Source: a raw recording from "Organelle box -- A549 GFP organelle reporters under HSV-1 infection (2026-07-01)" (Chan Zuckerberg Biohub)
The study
Live A549 human lung adenocarcinoma cells, each well carrying one GFP-tagged organelle marker, are filmed uninfected or infected with mCherry-tagged herpes simplex virus 1 at MOI 3, on a spinning-disk confocal.

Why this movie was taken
It is one field of the uninfected control well A4 (9 fields), a comparison for infected well B4 (16 fields). It was not chosen for what it shows and may be uneventful. Four panels show the same field. Top left: GFP-tagged ACTB (actin cytoskeleton), maximum projection that may not span the cells' whole depth. Top right: label-free phase reconstructed from brightfield, one plane. Bottom left: the virus's mCherry channel, one plane; no virus was added to this well. Bottom right: Hoechst (DNA), one plane. There are 7 frames, at 0, 3, 6, 9, 12, 15 and 18 h after virus was added to the infected wells; 0.351 µm per pixel. Cells can move, divide or detach unseen between frames. Fluorescence is reduced in size, with fixed contrast and gamma 0.7; the brightest parts can saturate. Bleaching, drift and focus are not corrected. Fields of one well may overlap and are not independent replicates.

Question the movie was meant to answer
How do the actin reporter, cell shape, cell number and nuclei behave over 18 h without infection?

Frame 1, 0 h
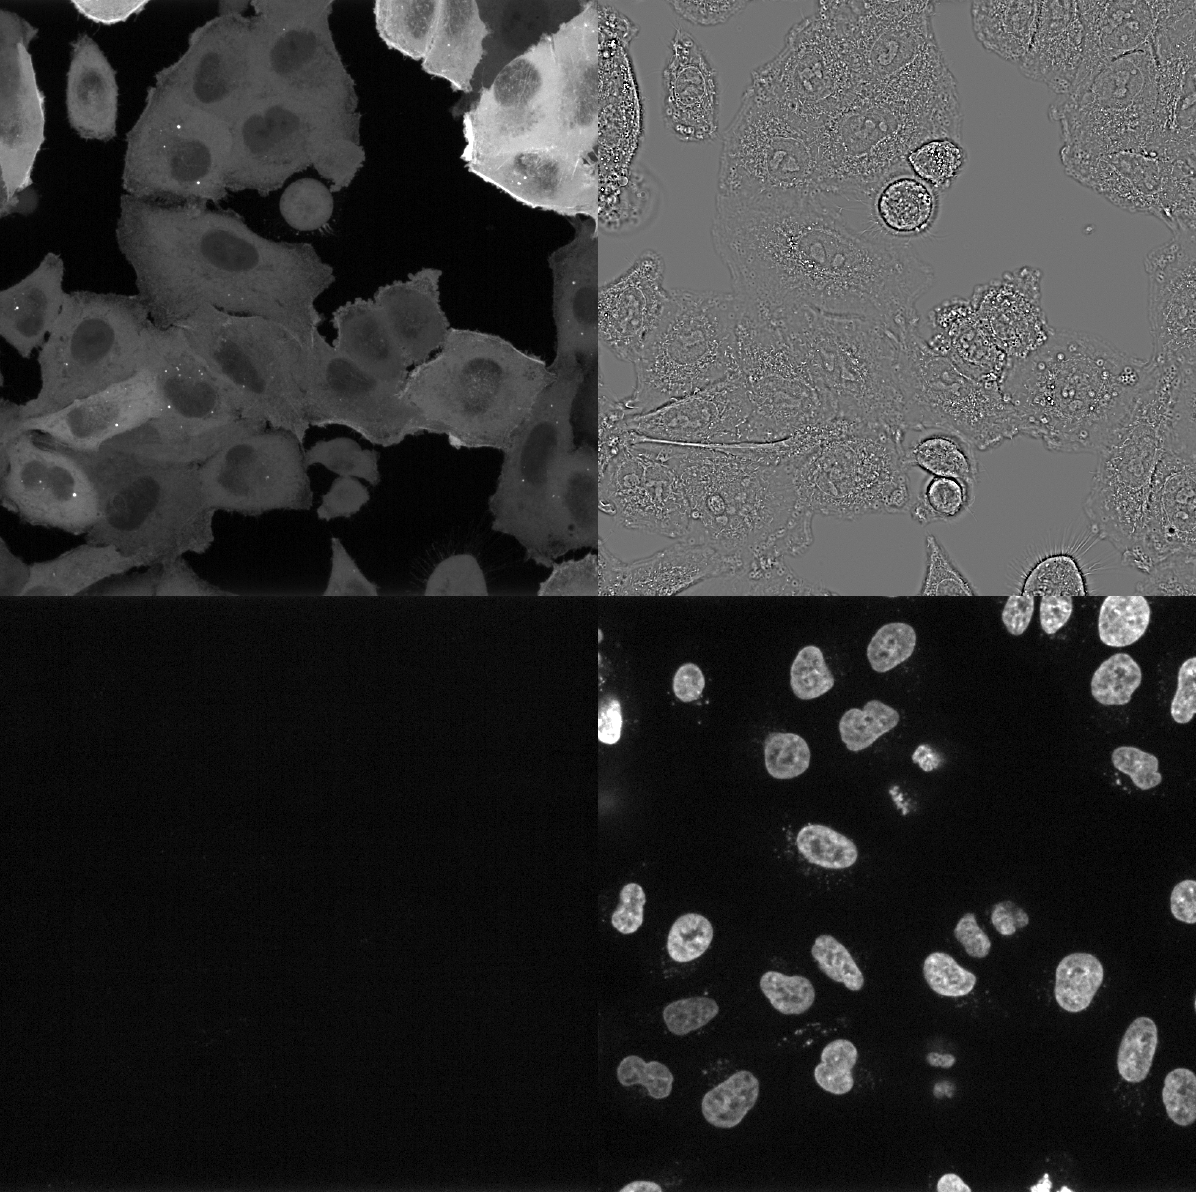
A549 cells are lung adenocarcinoma epithelial cells that spread and join into sheets, and their actin continually cycles between soluble monomers and filaments. Filaments push out the cell margin, brace cell contacts and, in mitosis, form the cortex that rounds the cell up. GFP-ACTB enters both pools, so diffuse signal need not mean filaments. This virus-free well sets the baseline for growth, shape change and death over 18 h, against which infection can be judged.

The culture is subconfluent and cycling. Most cells lie flat in islands with open space to spread into, and their reporter is largely cytoplasmic, lower over nuclei and brighter along some ruffled margins. Expression differs severalfold between cells, so brightness alone does not measure filament content. Most nuclei are smooth-edged interphase ovals, some lobed. One rounded cell beside the upper island holds a ragged chromosome bar, consistent with a metaphase plate seen edge-on; its rounded neighbour has compact chromatin that could be mitotic or dying. At the lower edge, a rounded cell with bright chromatin keeps radiating retraction fibres, probably in mitosis. Two small touching cells with small, dim nuclei may be new daughters, though dying cells are possible. The mCherry channel is dark, as expected without virus.

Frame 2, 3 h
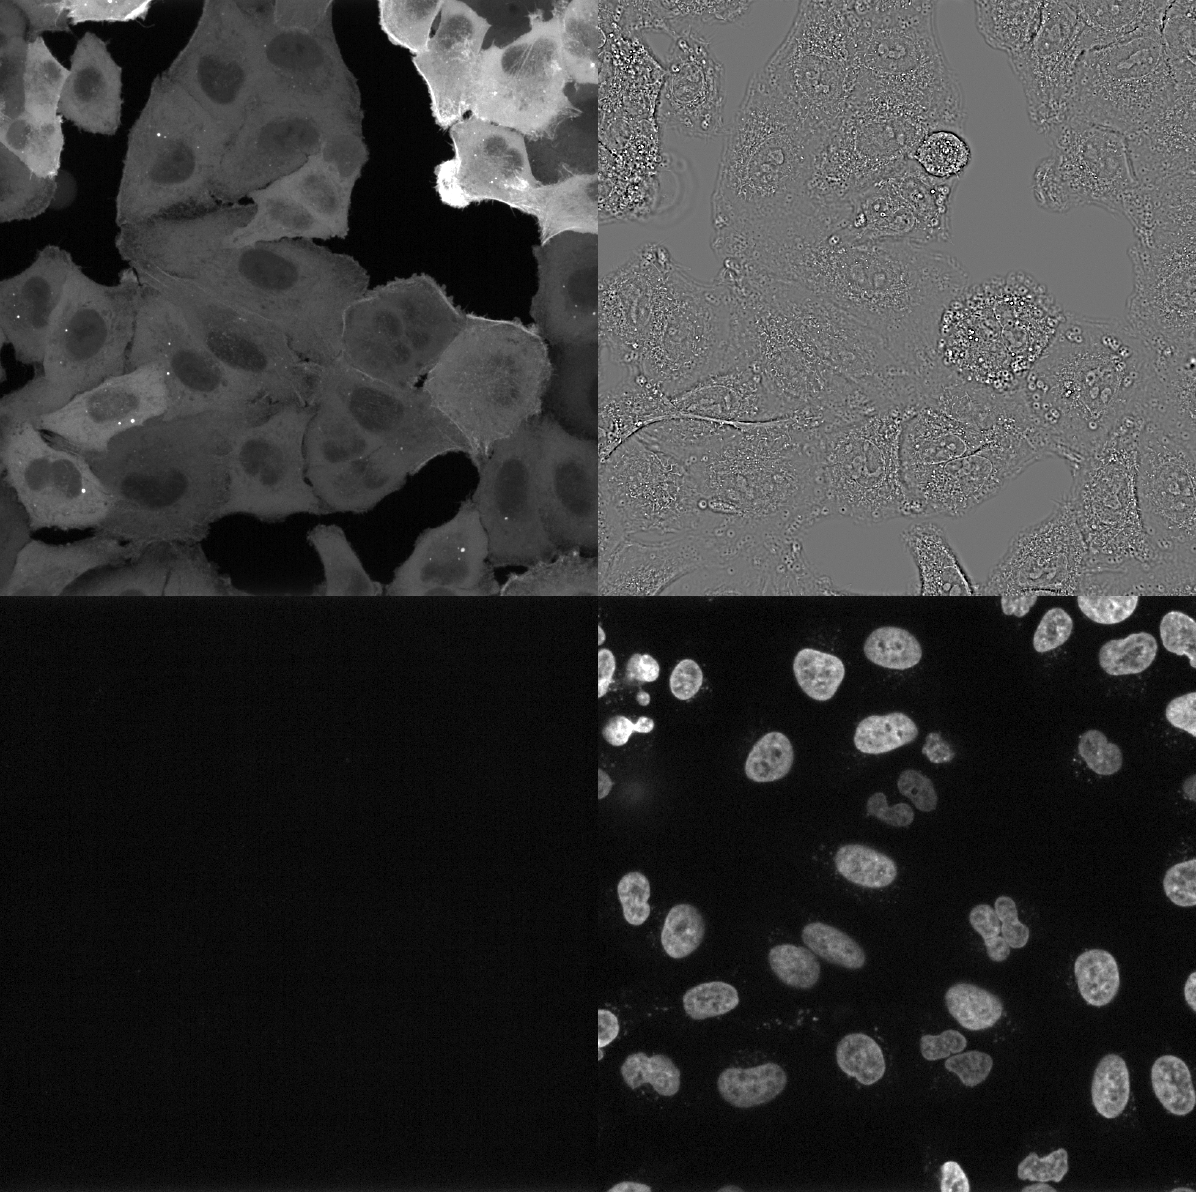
Cells are finishing mitosis and respreading, which narrows the gaps: cell-free area falls from about 32% to 19% of the field. The metaphase cell has been replaced by two adjacent, flattened cells with small, dim nuclei, probably its daughters; the cortical actin that kept it round must have been remodelled into spreading edges. The small touching pair at 0 h now looks like daughters rather than dying cells, because both have flattened and their nuclei have grown. The fibre-bearing cell at the lower edge has apparently also flattened.

The other rounded cell has not progressed: its chromatin remains compact and ragged after 3 h. Its GFP-ACTB is even, with no nuclear shadow and only slightly weaker than in the island, so delayed or arrested mitosis is likelier than death. At the left edge, two bright-reporter cells hold very bright chromatin with small satellites; both are spread and show nuclear shadows, favouring faulty segregation over apoptosis. Beside them an out-of-focus round object with weak reporter and a Hoechst haze may be a detached, dying cell. The granular pair in the central island now presses together within one rounded outline. Its two nuclei have each become bilobed, but a faint reporter line still separates them, so they are probably two adjoining cells, perhaps recent daughters. Division and some nuclear abnormality are therefore part of this virus-free baseline; mCherry stays dark.

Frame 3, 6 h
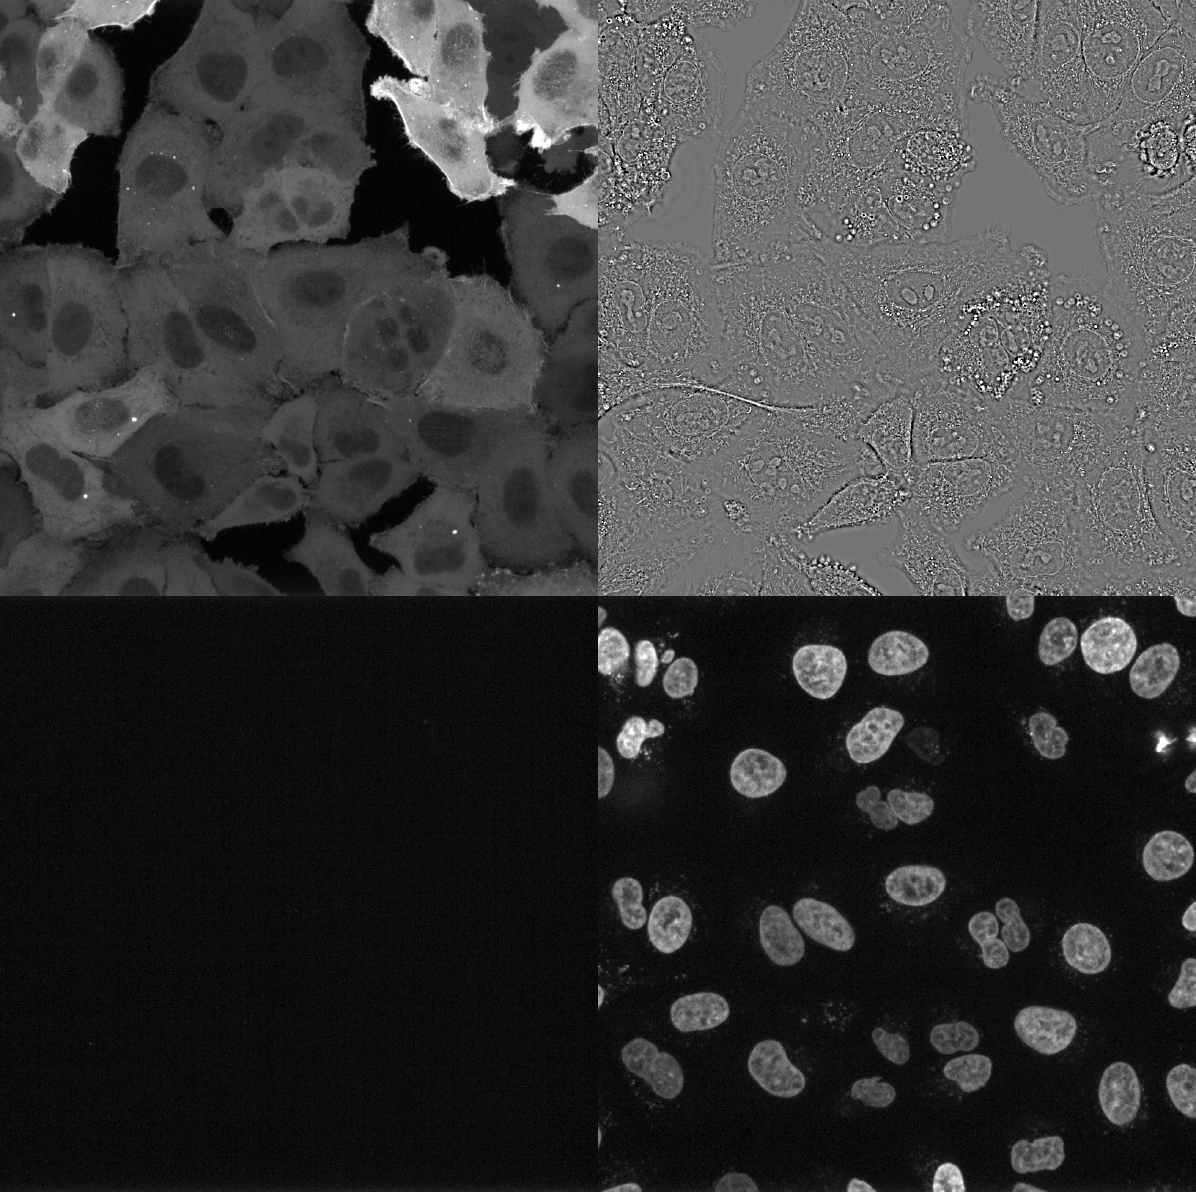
Cells are still cycling and spreading, now with a complete division inside one interval. In the lower central island, a single flat cell with one large nucleus has been replaced by two small, angular cells with small, dim nuclei, so rounding, cytokinesis and the start of actin-driven respreading probably took under 3 h. At the right edge, a low-reporter cell has rounded and very bright, compact chromatin lies in two masses, consistent with anaphase or telophase, although apoptotic condensation can look similar.

The stalled rounded cell has lost its compact chromatin and flattened, leaving one very faint nucleus. A sharp nuclear outline and a new GFP-ACTB shadow suggest that it left mitosis late and rebuilt a nucleus, probably without dividing. Its Hoechst signal has fallen more than fivefold, against about a sixth in an undivided neighbour. The sharp outline makes an out-of-plane nucleus unlikely; loss of dye or of chromatin remains possible. The left-edge nuclei persist with satellites in attached cells, as expected after faulty segregation. In the granular pair, a contact line visible in phase runs between the two bilobed nuclei, supporting two tightly joined cells rather than one multinucleate cell. mCherry remains dark.

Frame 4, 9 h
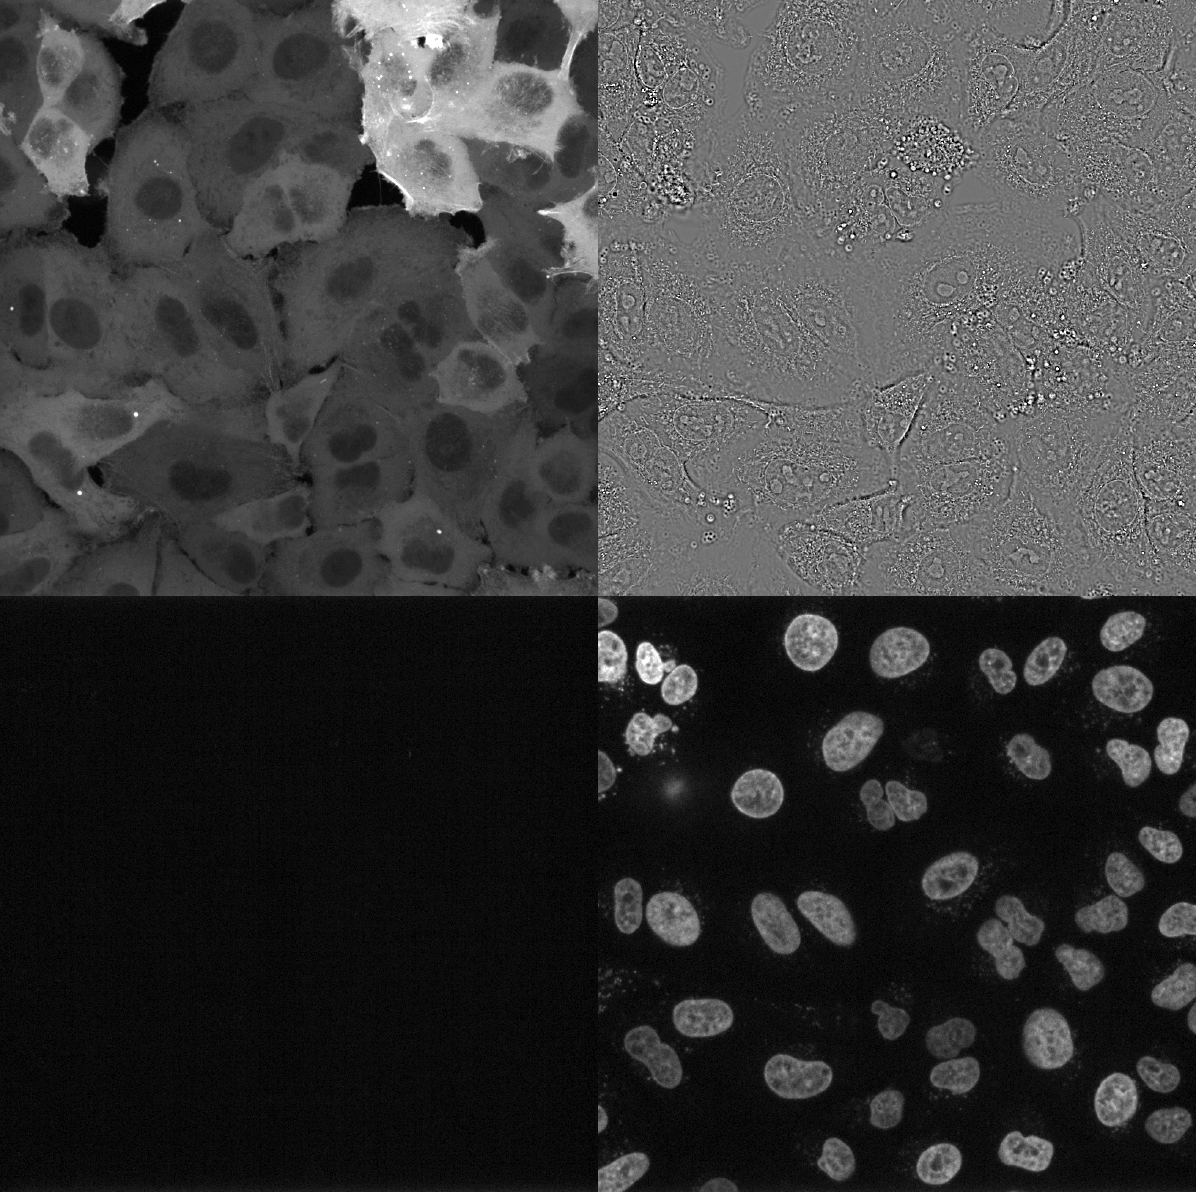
The culture is approaching confluence: cells are still dividing, while those bordering open space spread and move into it. The large gap beside the high-reporter cells and the lower gaps have mostly closed, taking cell-free area from about 10% to 2%, and free margins have become contacts. This probably combines actin-driven protrusion with added daughters; migration into the field may contribute.

The right-edge cell has apparently completed division, with two lobed interphase nuclei replacing its condensed masses, so mitosis is the better reading than apoptosis. Beside the granular pair, a brighter-reporter cell has been replaced by two similar, smaller ones, probably daughters. Another likely pair lies near the lower right edge.

The granular pair has lost its rounded actin outline and flattened into the sheet. Its two nuclei are larger but still bilobed and touching, so both cells survive without resolving the lobes. The faint nucleus still leaves a clear GFP-ACTB shadow, weakening the idea that it is degrading, though its low Hoechst signal is unexplained. mCherry remains dark.

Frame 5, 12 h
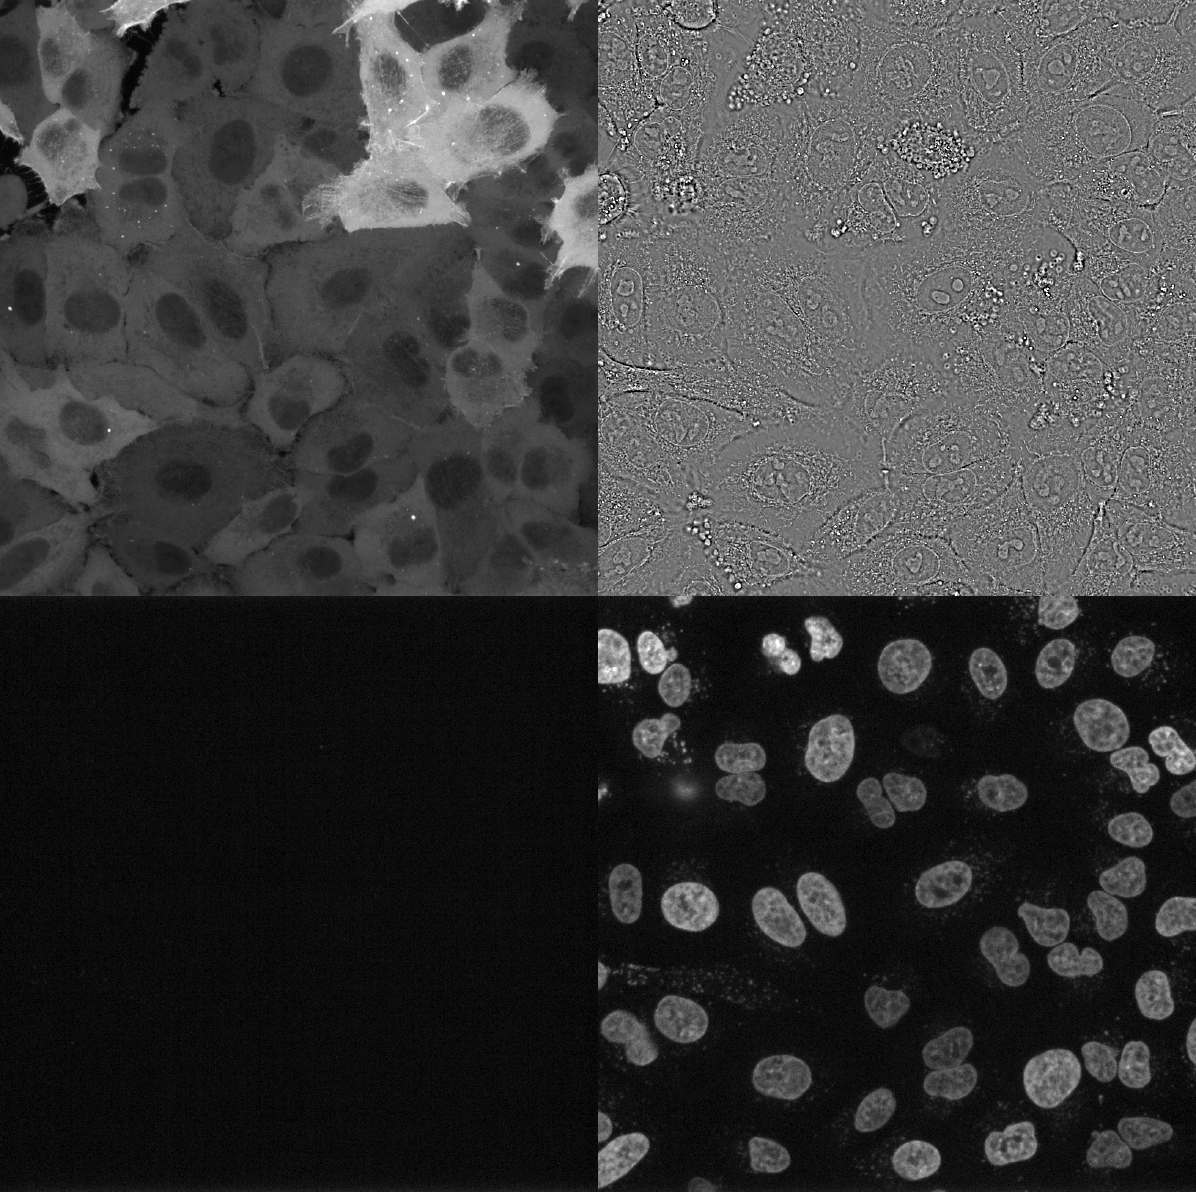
Cells keep dividing as the sheet nears confluence, so crowding has not yet stopped the cycle. Below the upper-left island, one large round nucleus has been replaced by two smaller, dimmer, closely apposed ones, consistent with recent division, although a binucleate cell is possible. Nearby, another large smooth nucleus has given way to a lobed nucleus and a bright two-part body, probably daughters after faulty segregation; apoptotic fragmentation is less likely because both leave GFP-ACTB shadows in flattened cells. Near the lower right edge, one bright nucleus beside an earlier daughter pair has also become two dimmer ones.

A high-reporter cell has advanced a spiky margin into the adjoining gap, probably by actin polymerization, and the small angular daughters in the lower island have broadened. Conversely, a flat cell at the left edge has rounded, opening a space bridged by thin retraction fibres. Its reporter is even, without a nuclear shadow, and bright, ragged chromatin shows at its cut edge, so this is probably mitotic rounding.

The two bilobed nuclei of the granular pair have moved apart, as expected of separate cells. The faint nucleus persists; mCherry remains dark.

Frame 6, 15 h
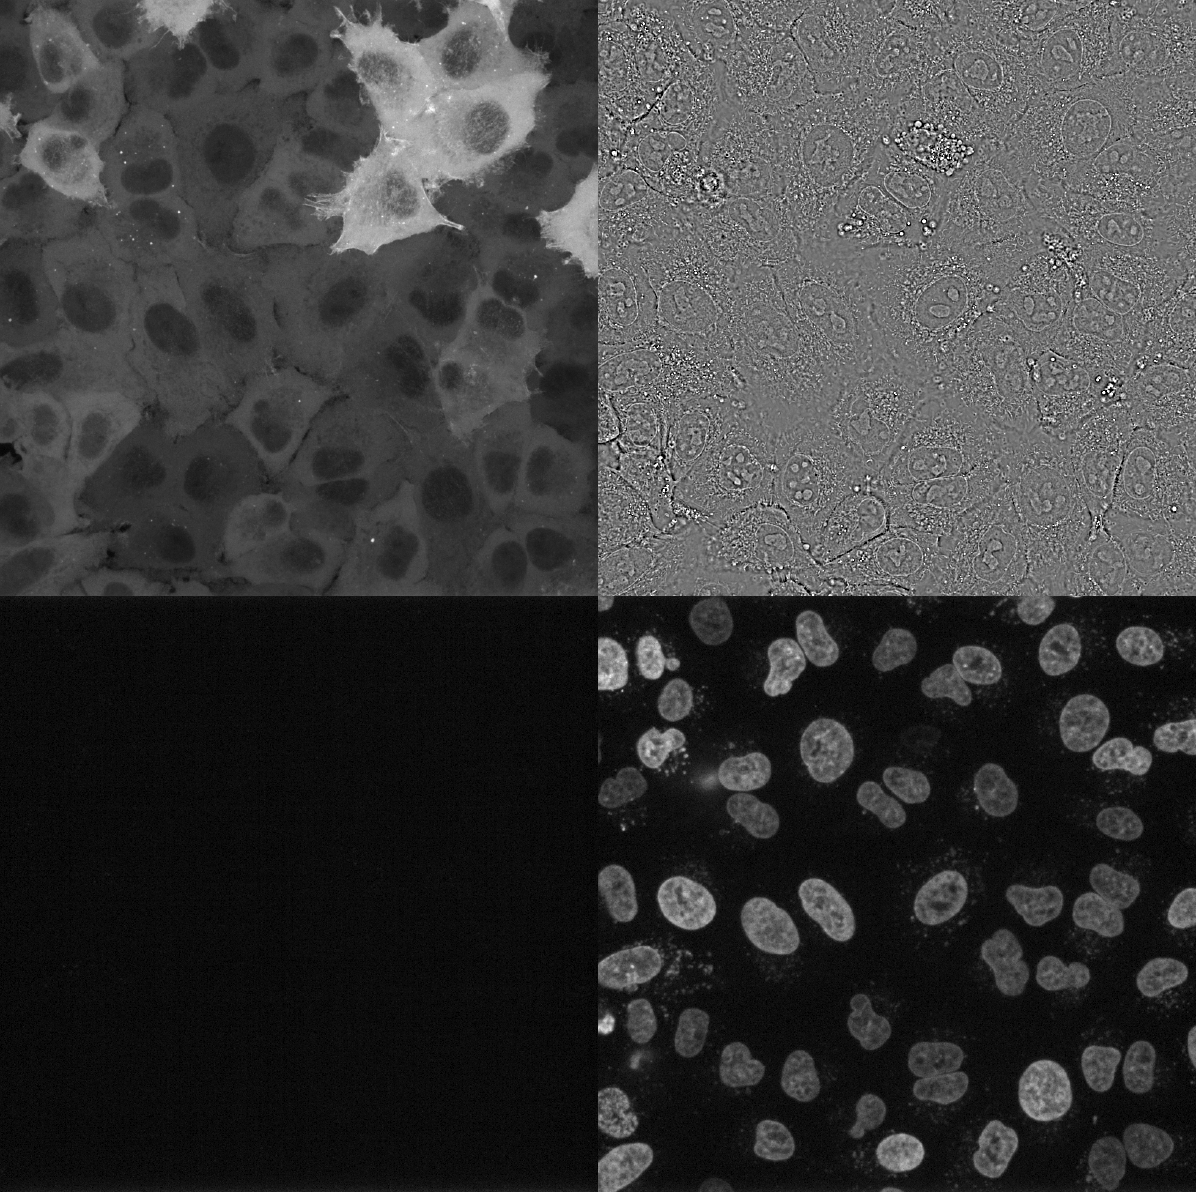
Cells are still dividing in an almost continuous sheet, so contact has not halted the cycle by 15 h. At three sites, one large nucleus has been replaced by two smaller, mostly dimmer ones: near the top, in a low-reporter cell of the lower island, and in the brighter-reporter cell at the lower left. All six already lie in flattened cells, so rounding, cytokinesis and respreading again probably fit within 3 h. Mitosis continues at the lower left edge, where a rounded cell holds very bright, compact chromatin and a neighbour's coarse, grainy chromatin suggests prophase.

Farther up the left edge, the rounded cell and its fibre-bridged space have given way to a flat cell with a dim, bilobed nucleus, so it has apparently left mitosis and respread; only one nucleus is in view. The bright two-part chromatin body below the upper-left island has become a larger, dimmer lobed nucleus, favouring decondensation after division over apoptosis.

High-reporter cells keep spiky margins, but the lower one has narrowed, leaving pointed tails, so local retraction accompanies protrusion. The faint nucleus persists; mCherry remains dark.

